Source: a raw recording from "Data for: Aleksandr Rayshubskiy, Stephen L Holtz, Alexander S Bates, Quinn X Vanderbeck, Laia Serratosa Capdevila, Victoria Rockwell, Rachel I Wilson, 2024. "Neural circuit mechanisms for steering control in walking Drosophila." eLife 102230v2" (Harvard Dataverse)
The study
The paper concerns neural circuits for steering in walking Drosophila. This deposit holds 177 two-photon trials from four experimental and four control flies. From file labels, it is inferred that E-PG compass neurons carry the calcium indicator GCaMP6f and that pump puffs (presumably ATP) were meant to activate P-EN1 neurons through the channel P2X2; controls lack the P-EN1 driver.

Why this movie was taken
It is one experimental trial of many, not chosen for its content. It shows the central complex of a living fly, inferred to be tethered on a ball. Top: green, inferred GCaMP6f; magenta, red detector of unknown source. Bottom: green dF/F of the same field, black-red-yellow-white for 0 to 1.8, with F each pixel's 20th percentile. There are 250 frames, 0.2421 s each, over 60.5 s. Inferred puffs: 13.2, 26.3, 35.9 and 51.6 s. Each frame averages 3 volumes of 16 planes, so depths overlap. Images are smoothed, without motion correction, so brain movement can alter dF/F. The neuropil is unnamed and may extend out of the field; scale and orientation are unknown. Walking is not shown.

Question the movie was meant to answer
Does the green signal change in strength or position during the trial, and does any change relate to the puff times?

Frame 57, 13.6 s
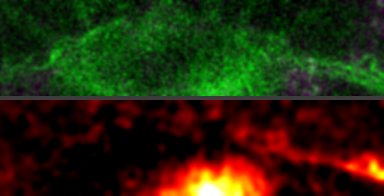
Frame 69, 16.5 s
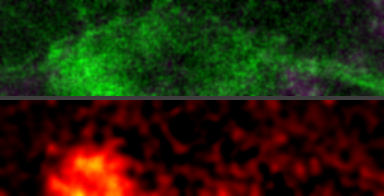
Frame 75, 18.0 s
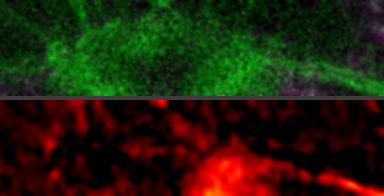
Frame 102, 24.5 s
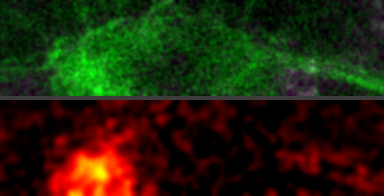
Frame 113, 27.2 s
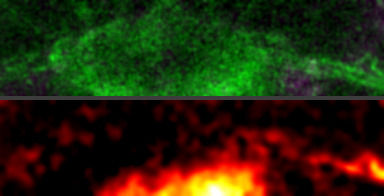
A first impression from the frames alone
After landing, the displaced bump moves farther up the strand side before it switches back. Seen: after the first, second and fourth puffs the E-PG bump appears low and later leans or moves up the strand side, with a smaller shift after the third. It is then lost and the far shoulder regains activity, with no crown peak. Thus the last visible motion is up the strand side, away from the lower arc by which the bump arrived at 27.2 s. Inference: a simple relaxation or a smooth corrective turn back along the arrival path would reverse direction. The pattern instead suggests continued P-EN1 drive followed by a switch between two activity sites, or a turn that takes the other way round too fast to sample. This hysteresis could separate attractor switching from corrective turning.

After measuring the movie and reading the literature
Pushed compass signal drifts on before returning
In one fly, after 12 of 13 presumed ATP puffs the activity spot in the brain's compass jumped to one side and then appeared further along in the same direction within one to five seconds; the movies do not show by which route it came back, or what caused the drift.

E-PG neurons tile the ellipsoid body and hold one bump that reports heading; P-EN1 neurons push it round in turns. Here puffs, presumably ATP, drive P-EN1. The tests that would settle the claim are missing: ball yaw and the native volume rate were not available, and the control-genotype and no-puff movies opened were unusable. Strand-side visits without a recent puff can drift alike, so the drift is not shown to be caused by the puff.

What is seen, in one fly: the bump lands low on the strand side (125-148 degrees) in 13 of 13 puffs and is later found further up in 12 of 13, median 34 degrees. In the main movie the shifts are 12, 42, 9 and 28 degrees. The measure exaggerates, because dim frames pull the centroid to the middle, but all four main shifts survive in bright frames (10-34 degrees). In trial 26 two of three bright-frame shifts are only a few degrees to 8. In-plane motion was under 1 px in main, up to 6 px before correction in trial 08; a tighter crop there kept every sign.

That the last motion is always upward is wrong: main puff 1 moves down before the far side wins, and trial 26 puff 31.4 s reverses visibly.

The return route is undetermined. The far side first reappears low in 8 of 13 puffs and not in 5, which favours the lower arc. But lower-arc signal rises clearly in only 1 of 9 crossings and modestly in 1; 7 show none. The clearest lower-arc return, trial 08 puff 6.0 s, is the one puff without upward drift. One puff of 13 continues over the crown. Both sides are active at the crossing in 6 of 9 puffs viewed, for about 1 s in 2. A handoff would look so; so could a fast turn, since each frame averages three volumes of 16 overlapping planes, calcium decays slowly and the ring bottom is cropped. Averaging could therefore have produced the apparent switch; it does not readily produce the upward shift.

The nearest paper opened is the source itself: it reports the jump, the stereotyped landing and a compensatory turn 1.0-1.5 s later that returned the bump in 40% of trials by the shortest path. Only the onward drift and two-site crossings are left as new, and P-EN cells exciting and leading E-PGs make drift expected under drive. Verdict: drift real in this fly, cause untested; hysteresis not shown, switching not excluded.

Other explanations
1) Handoff between two sites (hysteresis proper), about 0.3. For: both sides active together at the crossing in 6 of 9 puffs viewed frame by frame (main frames 64, 118, 226; trial 26 frames 161-164; trial 08 frames 31-33 and 184-187), lasting about 1 s in 2 of 9; no lower-arc rise in 7 of 9. Against: frames average 3 volumes, GCaMP6f decays slowly (established knowledge), low re-entry in 8 of 13.
2) Return the other way over the crown, about 0.1. Seen in 1 of 13 (trial 08, 30.0 s); trial 08 at 49.9 s and trial 26 at 13.0 s also show later crown activity without a clear far return. No crown transit peak in the 9 crossings tested.
3) Crop, depth averaging, motion or dim-centroid bias makes the upward shift, about 0.15. Bias inflates sizes, but 4 of 4 main shifts survive in bright frames. Axial motion was not tested.
4) Ordinary drift unrelated to the puff: frames 81-88 (130 to 110) and 242-247 (136 to 103, dim at the end) look alike without a recent puff. Not excluded.

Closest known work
Nearest opened: PMC12279373 (opened in part), the same experiment: same jump, stereotyped landing and return, with return attributed to a turn along the shortest path. Left as new: only the onward drift after landing (12 of 13 puffs, one fly) and two-site crossings (6 of 9 viewed). PMC5440168 (opened at keyword passages): P-ENs excite E-PGs and the P-EN bump leads in turns, so onward motion under drive is expected; stimulation there was ex vivo. PMC10881393 (opened at keyword passages): FC2 stimulation sets goal angles; different cells. PMC9286743 (abstract only): ring attractor model. Green et al. 2017 and 2019, cited by the source, were not found by search and not read; they may already show this.

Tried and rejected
Crop, in-plane motion and saturation as sole cause of the shift: not sufficient; larger in-plane motion in trial 08 and untested axial motion remain caveats. Lower-arc sweep shown directly: fails in 7 of 9 crossings. Crown as usual route: 1 of 13. 'Last motion always upward': contradicted by main puff 1, trial 26 puff 31.4 s and trial 08 puff 6.0 s. Puff specificity: unproven. Trial 11: horizontal bands, unusable. Fly 23: ring cropped. Control fly 04: sampled frames dim and mottled. Main lower-arc values use edge pixels and are weak evidence.

